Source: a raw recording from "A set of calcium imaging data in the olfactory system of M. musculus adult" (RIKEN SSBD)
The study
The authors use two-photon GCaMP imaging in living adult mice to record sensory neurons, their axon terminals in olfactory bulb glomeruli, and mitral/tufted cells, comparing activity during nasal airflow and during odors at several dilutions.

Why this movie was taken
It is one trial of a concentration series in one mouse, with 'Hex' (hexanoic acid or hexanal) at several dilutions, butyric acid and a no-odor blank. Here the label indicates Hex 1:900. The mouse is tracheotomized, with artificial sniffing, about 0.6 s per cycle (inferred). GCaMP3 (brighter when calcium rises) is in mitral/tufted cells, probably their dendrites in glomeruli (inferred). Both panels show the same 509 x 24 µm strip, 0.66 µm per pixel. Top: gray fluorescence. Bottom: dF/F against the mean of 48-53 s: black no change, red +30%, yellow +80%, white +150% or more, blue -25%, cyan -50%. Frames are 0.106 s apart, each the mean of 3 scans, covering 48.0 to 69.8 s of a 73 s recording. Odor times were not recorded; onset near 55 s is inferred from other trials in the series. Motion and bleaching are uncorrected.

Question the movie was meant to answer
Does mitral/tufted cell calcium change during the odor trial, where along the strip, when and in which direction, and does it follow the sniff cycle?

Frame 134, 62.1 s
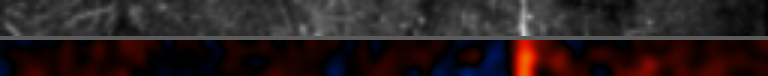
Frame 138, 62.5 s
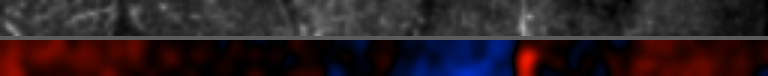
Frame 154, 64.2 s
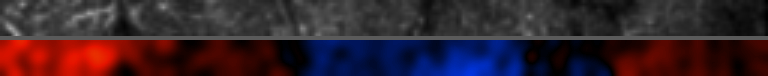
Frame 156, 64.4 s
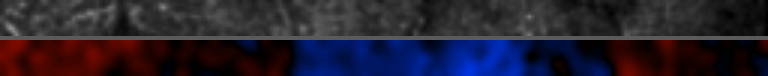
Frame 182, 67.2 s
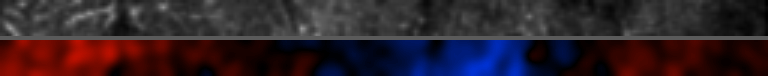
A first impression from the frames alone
Half of the excited territory goes below baseline and loses its sniff rhythm for over 7 s. Seen: this half drops from about -1% at 62.1 s to about -13% and stays there to the end, with sniff swings under ±1% against about ±4% before odor. The far half, excited equally fast and almost as strongly, stays only slightly low. The border is sharp and about 73 µm from the other edge of the low zone. Inference: the pre-odor level may include sniff-driven calcium, so loss of the rhythm and of the mean could be one event, a glomerulus that no longer responds to airflow. Candidates are receptor adaptation, presynaptic inhibition of sensory axons, or residual odor occupying the receptors. A local blood-volume rise could darken tissue after strong activity, but absorption should barely reduce the relative rhythm. A shared excitation followed by two opposite aftermaths suggests two units.

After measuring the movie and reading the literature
One smell-driven zone stops following sniffs afterwards
In one mouse, after a smell stopped, relay-cell calcium in one strongly driven zone stopped following the sniffs and sat below its resting level until the movie ended about seven seconds later, in three of three trials with that smell, though other strongly driven zones did not all do this.

What cannot be tested here comes first. There is no axon-terminal signal, reference dye, airflow trace or drug, and recording stops about eight seconds after odor, so the cause and full duration are open. The wider claim that every strongly driven zone goes silent was tested and failed: only 5 of 9 zone-trials lose more than half their rhythm.

What is seen: each artificial sniff of clean air drives a small calcium pulse in most zones. Hex excites x 410-635. When it ends, the part left of the thin process stops following the sniffs, with amplitude falling from 3.9% to 0.6%, and settles at -13.5% until the movie ends. This occurs in 3 of 3 Hex trials at the same border (rhythm ratios 0.11-0.25, mean -11 to -14%) and not in the one blank, where this zone's rhythm never drops below 2.9% in a window of that length.

Counter-cases: in the butyric trial this zone, barely driven, lost half its rhythm with -2.7% mean. Butyric silenced one zone that it drove (x 135-280) but left two others brighter and more rhythmic. Hex drove the far half almost as strongly, and it lost most of its weak rhythm in only one of three trials.

Are lost rhythm and lost mean one event? In the Hex trials the change of mean is 3.7 times the change of rhythm (r 0.98; 0.97 without the near zone; 0.98 in the gray panel). Summed pulses decaying over 0.45-0.75 s predict 2.4-4.0. The near zone alone gives 4.0, above the 2.3-3.2 expected from its own decay, so some extra loss remains. Outside Hex trials the relation weakens: butyric slope 1.6, blank r 0.29, all 30 zone-trials r 0.88. I hold the single-event reading at about 65%, for this zone.

This also removes the 'two opposite aftermaths': the far half ends slightly low and had little rhythm to lose.

Could processing produce it? Averaging three scans keeps 95% of a 1.67 Hz rhythm and acts equally before and after; pre-odor rhythm placed on the post-odor level and re-quantised is recovered at 3.4-3.7%; the gray panel agrees. Normalising to 48-53 s sets zero but cannot remove a rhythm. The strip is a thin excerpt, so whole glomeruli are not seen. Bleaching or absorption would scale rhythm and mean together; they may add slightly to the mean.

Nearest opened paper: PMC4585128, a peripheral habituation of later odor responses. Left as new is the loss of the clean-air rhythm and resting level. Iwata 2017, the probable source, was not readable and may plot it.

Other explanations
Percentages are judgement. The first four concern whether the near-zone loss is real; the rest concern its cause, untested.
- Focus or lateral motion: about 3%. Same border in 3 of 3 trials, shift no more than 0.05 px, neighbours unchanged or rising. Refocusing without lateral shift has no direct test.
- Photobleaching or blood absorption: about 4% as the main cause. These scale rhythm and mean together; rhythm falls 75-89%, mean 11-14% (22-27% in gray). The far half, similarly driven, hardly drops. A small share of the mean drop is not excluded.
- Sniff pump failure: about 1%. x 0-115 and x 135-280 keep ratios 0.83-1.08 in the three Hex trials.
- Display or averaging: about 1%. See the injection control.
- Residual odor: about 10%. Loss does not grow with dose over 27-fold; least at the strongest (ratio 0.25 at 1:300, 0.11 at 1:8100).
- Receptor-neuron adaptation or after-hyperpolarization: about 35%.
- Presynaptic inhibition of axon terminals: about 20%.
- Mitral/tufted after-hyperpolarization or local inhibition: about 30%. Failure of the rule in 4 of 9 driven zone-trials fits none of these simply.
- Two units: the far half may be a separate glomerulus; anatomy not resolved.

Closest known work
Nearest opened:
- PMC4585128 (opened at passages): 30 s odor lowers later M/T GCaMP2 glomerular odor responses to about 70% at 1 min, recovering by 6 min, with responses to nerve-layer stimulation intact, so adaptation is probably peripheral. Same: glomerular after-effect of odor in M/T calcium. Left as new: loss of the odor-free sniff rhythm with the resting level, after about 6.5 s of odor, in one zone.
Others:
- PMC8059884 (opened at passages): M/T suppression usually accompanies reduced glutamate; passages concern suppression during odor.
- PMC13116878 (opened at passages): resting glomerular calcium partly airflow-driven; no after-odor loss in passages read.
- PMC3610170 (opened at passages): M/T fluorescence modelled as summed sniff responses; not applied to post-odor loss in passages read.
- PMC7378796 (opened at passages): sniff-locking without odor; no post-odor loss found.
- PMC6597857 (opened at passages): suppression visible only when ongoing activity is high.
- PMC5719977, PMC3027679, PMC8474650 (keyword look only): no match.
- Iwata 2017 (not opened).

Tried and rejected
- 'The loss follows whichever zone the odor drives' (my earlier wording): rejected, 5 of 9 zone-trials; butyric x 0-115 stays at +50% with rhythm 2.01% to 7.44%, x 300-405 at +6% with 1.21% to 2.95%, and at Hex 1:300 the far half's ratio is 1.14.
- Two opposite aftermaths: rejected; the far half falls slightly too.
- A universal mean-rhythm line: rejected outside Hex trials.
- Recovery between trials: the near-zone rhythm is 3.80% before 1:300 and 3.93% before 1:900, consecutive by file number. That is one pair, and file number as trial order is inferred; the trial before 1:8100 was not opened.
- Low pre-odor rhythm of x 0-115 and x 300-405 in the butyric trial (2.0%, 1.2%) is unexplained.
- Shift, bleaching, absorption, pump failure: rejected as main causes.
- Dose growth expected from residual odor: not seen.

